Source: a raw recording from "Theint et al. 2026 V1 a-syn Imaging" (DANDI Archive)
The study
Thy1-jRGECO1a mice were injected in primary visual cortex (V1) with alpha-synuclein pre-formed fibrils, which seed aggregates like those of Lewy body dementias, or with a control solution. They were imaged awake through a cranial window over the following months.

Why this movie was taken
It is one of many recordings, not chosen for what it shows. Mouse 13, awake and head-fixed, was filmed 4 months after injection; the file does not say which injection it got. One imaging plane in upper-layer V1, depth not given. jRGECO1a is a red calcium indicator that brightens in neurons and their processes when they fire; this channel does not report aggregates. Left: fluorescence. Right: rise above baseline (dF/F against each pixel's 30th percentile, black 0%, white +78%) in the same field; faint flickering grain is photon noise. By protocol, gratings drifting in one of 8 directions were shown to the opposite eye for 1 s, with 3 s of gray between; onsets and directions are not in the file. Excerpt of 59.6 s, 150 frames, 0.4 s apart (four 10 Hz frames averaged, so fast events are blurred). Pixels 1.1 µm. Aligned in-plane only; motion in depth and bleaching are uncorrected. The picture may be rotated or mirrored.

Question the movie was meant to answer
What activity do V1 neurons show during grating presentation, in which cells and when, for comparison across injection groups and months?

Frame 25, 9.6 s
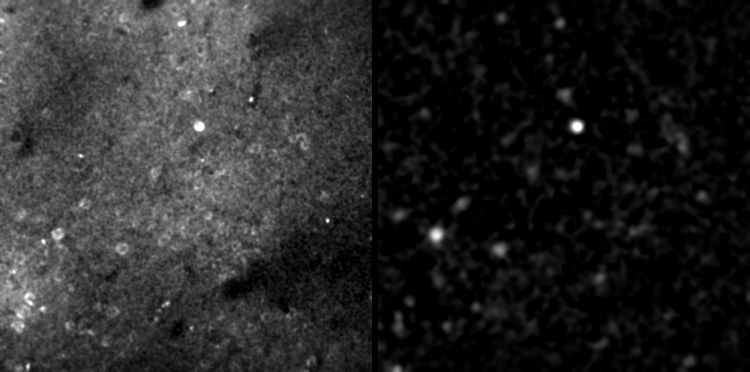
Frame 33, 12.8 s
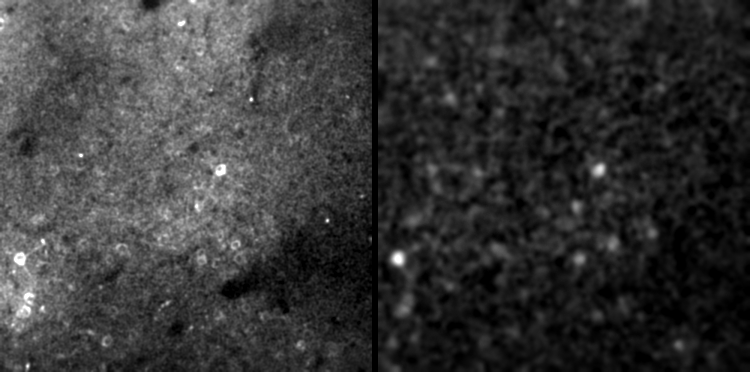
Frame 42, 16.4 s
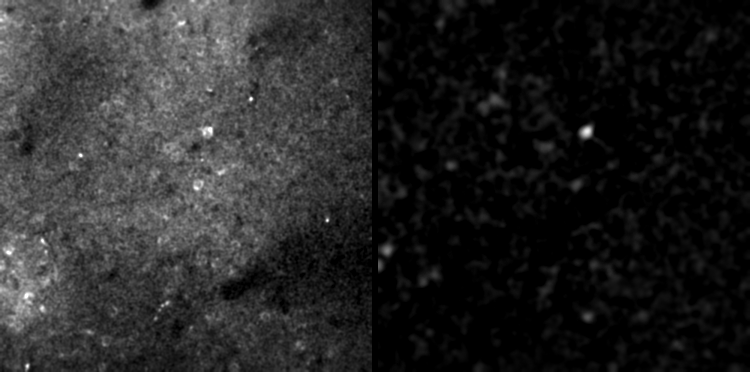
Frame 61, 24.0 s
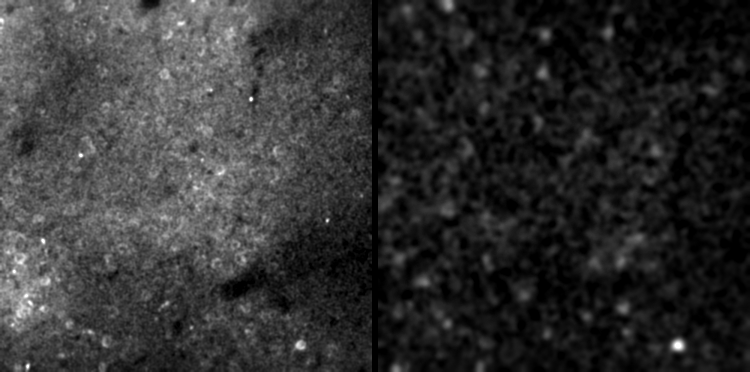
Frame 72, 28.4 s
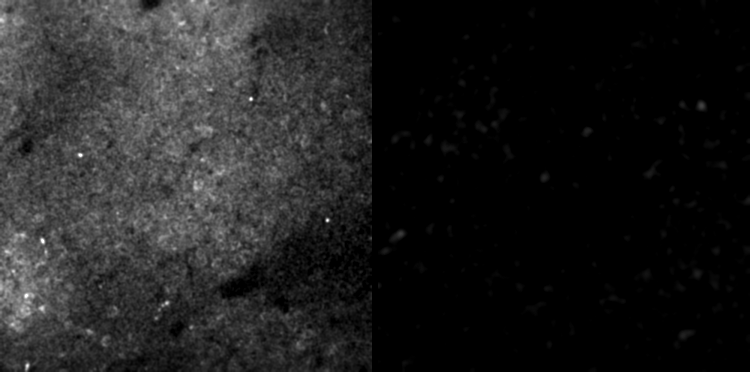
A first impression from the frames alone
Touching neighbours fire at different times in the 4 s cycle, and only the left one repeats precisely after 32 s. Seen and in the notes: the left cell fires at about 9.2, 21.2-21.6, 41.2-41.6 and 53.2-53.6 s. All four fall near 1.2-1.6 s modulo 4 s and form two 32 s repeats (9.2/41.4 and 21.4/53.4). The right cell is raised at 16.0-16.4, 20.4, 27.2-27.6, 39.6-40.8 and 44.0 s, mostly near 0 s modulo 4 s. Its only clear 32 s repeat is a weak signal at 59.6 s after 27.6 s. The summary says only that the two are uncorrelated; the possible split in both phase and selectivity is not described. Inference: one may prefer one part of the trial (for example offset) with sharp direction tuning, while the other prefers another part with broad tuning. Both are raised at 40.8 s, so some optical bleed-through or shared drive remains possible.

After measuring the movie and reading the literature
Touching neurons: one repeats every 32 s
Of two touching neurons in mouse visual cortex, one repeated its firing after 32 seconds, as about a third of active sites around it did, while its neighbour fired separately without a clear repeat, but one minute of film is too short to prove that the two differ.

Two neurons with touching bodies, about 13 um apart, fire at different times. They are truly two cells: in 13 of 13 frames where one peaks, the other stays within 10% of baseline, and demixing gives each its own component.

The limits come first. One minute holds only one possible 32 s repeat, with 27.6 s of overlap. The difference in repeatability between the two cells is not significant when trials are resampled (95% interval -0.51 to 0.90). No stimulus log, running trace or full session was available, so cause and mechanism are untested.

The left cell fires at 9.2-9.6 and 41.6 s, and at 21.6 and 53.2-53.6 s. Its trace correlates with itself at 32 s (r 0.57, above 61 of 61 circular shifts), and trial identities match (p 0.014-0.018). Two trial pairs carry this; three of its eight peaks have no partner, and the rank correlation is weak (0.17). The right cell gives r 0.005 and none of its seven peaks has a strong partner, though five have weak ones, and one off-peak trial window does repeat. The first reader missed its large event at 2.4-4.8 s.

The repeat is not special to the left cell. In this movie 53 of 152 sites have a 32 s correlation above 0.4; two other movies of this mouse give 33 of 114 and 59 of 130; three movies of two other mice give 25 of 309 in all. Eight directions at 4 s make 32 s, so a fixed order in this mouse is the simplest inference.

Repeating sites share one phase: 40 of 55 sites near 1.35 s modulo 4 s repeat, against 6 of 54 at other phases. The left cell is in the first group, so it is most probably an ordinary tuned responder and not an offset cell. The right cell, near 3.9 s, lies in the second; spontaneous, state-related or gray-period firing fits better than broad onset tuning, but variable driven firing stays possible.

The phase split holds for the seven strongest events (p 0.029, threshold chosen afterwards) and not for all fifteen (p 0.16). Neighbours with different phases are as common as chance predicts.

Close cells with unlike tuning, variable responses and cells unresponsive to gratings are described in mouse V1. The source paper could not be opened. A gray-period group is a weak lead, inconsistent across movies. Injection type is unknown, so no disease claim is made.

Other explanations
1. First reader's reading, sharply tuned offset cell (left) beside a broadly tuned onset cell (right): about 7%. For: strong-event phases differ. Against: 40 of 55 main-phase sites repeat at the left cell's phase, which makes that the normal grating response; off-phase sites repeat in 6 of 54; right r32 is 0.005. Caution: the right cell's repeat in the 2.0-3.2 s window keeps some form of driven response open.

2. Right cell driven but variable in gain or timing (running, arousal): about 25%. For: weak partners for 5 of 7 events and the 2.0-3.2 s window. Against: r32 zero, 40.4 s has no partner, anticorrelation around its preferred phase.

3. Right cell is a gray-period or grating-suppressed neuron (a subset of the main explanation): about 15%.

4. The two cells do not really differ in repeatability, only sampled differently in 60 s: cannot be excluded (bootstrap 13.5%).

5. Chance phase split: about 35% (p 0.16 all events).

6. Bleed-through or one cell in two masks: under 2% (13 of 13 peak frames).

7. Processing. Averaging to 0.4 s blurs timing but cannot create a 32 s repeat; every movie here was averaged and cut to the same 150 frames, yet those of mice 408 and 698 show no clear 32 s peak. The 59.6 s excerpt leaves 27.6 s of overlap, so it can easily hide or fake a difference between two cells. One plane: depth motion remains, but each touching cell brightens without the other.

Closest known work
Nearest: PMC4040453 (passages opened), mouse V1 calcium imaging: signal correlation and preferred direction do not depend on distance between cells. Same: close cells need not share tuning. Differs: many cells with known stimuli, no timing of a touching pair. Left as new: only this pair and the 32 s order visible in this mouse's files, which is a property of the stimulus.

PMC4974656 (passages opened): tuning similarity falls with distance (about 38 um), with substantial local diversity. This goes mildly against pure randomness; our 41 close pairs show no excess either way.

PMC5519560 (passages opened): cell responses to repeated gratings highly variable in layer 2/3. Same: unreliable cells. Differs: no phase split in the passages read.

PMC7092962 (passages opened): about half of mouse V1 neurons respond to gratings, depending on depth. Differs: no adjacent-pair test in the passages read.

PMC8643497 (passages opened): alpha-synuclein fibrils, awake two-photon imaging in S1; no gratings in the passages read.

PMC5078743 and PMC7591255: abstracts only.

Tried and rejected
- Bleed-through: rejected by demixing, 13 of 13 peak frames and far-side masks.
- Significant left-right difference in 32 s repeat: not obtained (bootstrap).
- Mutual antagonism: zero-lag r -0.18 is at the 5th percentile of shifts and similar (-0.16) at one 4 s multiple.
- Excess of opposite-phase neighbours: none in any of three mouse-13 movies.
- Finding the same cells in rec_16235783 or rec_16235780: registration peaks no better than for an unrelated mouse.
- Gray-period group as a general result: not significant in rec_16235783, neuropil-sensitive in rec_16235780.

